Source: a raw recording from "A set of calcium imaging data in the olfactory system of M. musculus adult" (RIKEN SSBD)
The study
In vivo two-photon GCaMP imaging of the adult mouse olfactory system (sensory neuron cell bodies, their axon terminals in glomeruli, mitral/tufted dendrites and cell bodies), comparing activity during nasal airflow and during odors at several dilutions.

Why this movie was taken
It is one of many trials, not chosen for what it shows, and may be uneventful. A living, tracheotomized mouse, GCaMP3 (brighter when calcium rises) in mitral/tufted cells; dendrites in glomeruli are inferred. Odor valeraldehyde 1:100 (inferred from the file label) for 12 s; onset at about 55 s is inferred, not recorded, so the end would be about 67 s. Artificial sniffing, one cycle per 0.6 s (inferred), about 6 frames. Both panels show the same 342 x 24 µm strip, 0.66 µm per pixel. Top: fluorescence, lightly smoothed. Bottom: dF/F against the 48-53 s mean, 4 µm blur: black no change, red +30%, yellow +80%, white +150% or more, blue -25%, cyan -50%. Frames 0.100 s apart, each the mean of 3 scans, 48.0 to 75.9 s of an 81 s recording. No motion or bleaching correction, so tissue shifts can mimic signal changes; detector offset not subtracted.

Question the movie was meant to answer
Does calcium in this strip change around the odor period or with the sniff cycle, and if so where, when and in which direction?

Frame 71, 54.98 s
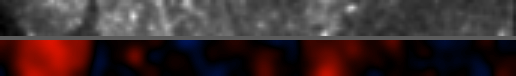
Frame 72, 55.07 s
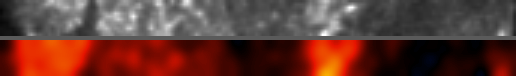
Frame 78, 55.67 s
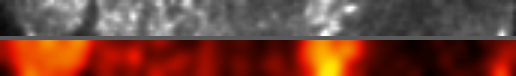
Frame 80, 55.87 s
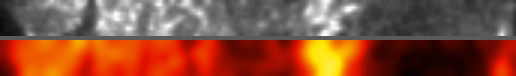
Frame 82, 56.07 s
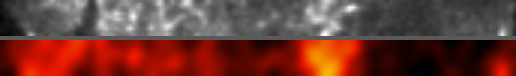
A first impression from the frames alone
The edge patch leads the bright neuropil within the sniff only while odor is present. Seen: at 54.98 s the edge patch is clearly raised while the bright neuropil stays near its mean, and at 55.67-55.87 s the bright neuropil is still climbing when the edge patch is at its peak. The notes measure a lead of about 0.04-0.05 s during odor, none under airflow before or after it, and report that three repeat trials agree. Known: sniff-phase timing is thought to carry odor information, and many sensory neurons also respond to airflow pressure. Inference: airflow and odor drive may reach the same glomerulus at different sniff phases, so odor would rewrite a glomerulus's phase rather than only scale its amplitude. The lead is under one frame, and the steeper rise of a larger response can look like an earlier one.

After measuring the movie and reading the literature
An odor makes one patch peak earlier each sniff
In four trials, probably from one mouse, the calcium pulse that one olfactory patch gives with every sniff arrives about 45-65 milliseconds earlier relative to a neighboring patch while valeraldehyde is on, and moves back afterwards; a citing paper says the study inferred to be the source already reported odor-induced timing shifts of this kind.

What could not be tested comes first: there is no airway-pressure or odor trace, no unaveraged scan, no other dilution, and all four trials show one field, presumably one mouse. The cause of the timing change is therefore open.

With artificial sniffing, several patches of mitral/tufted dendrites pulse every 0.60 s even without odor. During valeraldehyde the edge patch peaks before the bright neuropil in 73 of 76 sniffs, against 11 of 44 before odor and 19 of 48 after it. Its lead is 35, 33, 48 and 40 ms in the four trials.

The edge patch accounts for most of this. Compared with the adjacent spotted patch, it advances by 44, 47, 63 and 54 ms when odor arrives, and moves back by 54, 37, 38 and 61 ms afterwards; every interval excludes zero. Recovery is incomplete in trial 24. The advance fills the patch and stops at its border in 4 of 4 trials, as one glomerulus would, though that identity is inferred. The pulse is translated as a whole rather than cut short.

Other regions are not perfectly still. Relative to the spotted patch, bright moves 20-24 ms later in three trials and 11 ms earlier in one; the far-right spot moves 58 ms later in the main trial. Against the two weakest regions the return after odor often fails.

A larger response could look earlier. But bright's sniff amplitude grows 2.5-4-fold without advancing, and the smallest odor sniffs still lead when compared with the largest airflow sniffs; the match is close in one trial only (0.160 against 0.152; lag -42 against +12 ms). Simulated steps, decays and gains give 4 ms at most. Sniff-locked motion is below 0.1 pixel. Averaging three scans acts on all regions alike.

The reader's interpretation is partly supported: odor changes this patch's phase, not only its size. That odor and airflow drives arrive at different phases fits, and vector subtraction gives an added component leading by 95-137 ms, but this assumes linear addition, and circuit effects remain possible.

The finding is not new in kind. The likely source, Iwata, Kiyonari and Imai 2017, could not be opened. PMC12506969, which was, says that paper found odor-induced phase shifts of airflow-driven mitral/tufted oscillations, lost without mechanical stimuli. What may remain is the contrast within one strip: the patch that is retimed is not the one whose pulse grows most.

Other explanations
1. Larger response looks earlier (0.03). Against: bright's sniff amplitude grows 2.5-4-fold without advancing; edge grows about 1.4-1.6-fold and advances. The 4 smallest odor sniffs against the 4 largest airflow sniffs: trial 24, amplitude 0.160 vs 0.152, lag -42 vs +12 ms; trial 25, 0.154 vs 0.139, -40 vs +18; trial 22, 0.163 vs 0.135, -38 vs -8; main, 0.182 vs 0.142, -46 vs +3. Close matching only in trial 24; odor sniffs are larger in all.

2. Trend or gain artefact (0.01): simulated steps, decays, gains and power laws shift phase 4.2 ms or less.

3. Tissue motion or line timing (0.02). Sniff-locked motion is 0.08 pixel or less beside the patch and 0.06 or less in it (frame borders may make that estimate insensitive). Slow drift exists (about 0.6 pixel, 2.6 after odor in trial 25) but the phase moves back while that drift persists. Line timing cannot change with odor.

4. Airflow timing change at the odor valve (0.02): would move all regions the same way.

5. Faster truncation by inhibition or adaptation: half-rise advances as much as half-fall, so not truncation alone. A circuit-made change of phase stays open (about 0.35 as main cause).

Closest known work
Nearest result: Iwata et al. 2017, Neuron (not opened; no PMC copy found). Same: odor shifts the phase of airflow-driven mitral/tufted oscillations. Differences cannot be checked.

Nearest opened: PMC12506969 (passages), which summarises that result; its own work is on airflow discrimination.

PMC8059884 (passages): glutamate input to mitral/tufted dendrites has glomerulus- and odor-specific inhalation latencies; no odor-versus-airflow phase comparison in the passages read.

PMC3432043 (passages): odor changes the type of respiration-linked oscillation and firing in single rat mitral/tufted cells.

PMC12236928 (passages): earliest-activated glomeruli carry odor identity. PMC13116878 (passages): cites Iwata 2017 for airflow responses. PMC8578712: opened, search words not found. PMC6597857: abstract opening only.

Left as new: at most the contrast in one strip between an advancing patch and a bright region whose larger growth brings no advance.

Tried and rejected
Tested: response size, trend and gain artefacts, motion, truncation alone. Argued only: line timing and valve timing. Sniff frequency: changing the assumed value by 0.004 Hz left the main-trial shift at -44 ms. A check stopped on a software error after the main trial; a check completed it.

Dropped claim: 'from the first odor sniff'. Edge is earlier than spotted in the first 5 odor windows of all 4 trials (20 of 20), but the first window overlaps the onset step and windows 3-5 are small in two trials (-11 to -25 and -8 to -27 ms).

Corrected: 'edge alone moves' and 'weak regions too weak to use'; their results are now reported.

Data processing: each frame averages 3 scans, which delays and smooths all regions alike and cannot make a patch-specific, odor-dependent shift. At 6 samples per cycle a fast rhythm, such as heartbeat, could alias near the sniff rate; not testable without raw scans, but it would have to change with odor in one patch. Intensities come from smoothed 8-bit pictures with gamma undone and detector offset kept, which affects amplitudes more than phase. The excerpt keeps only 7 s before and 9 s after odor (11 and 12 sniffs), so airflow estimates are the noisier ones.

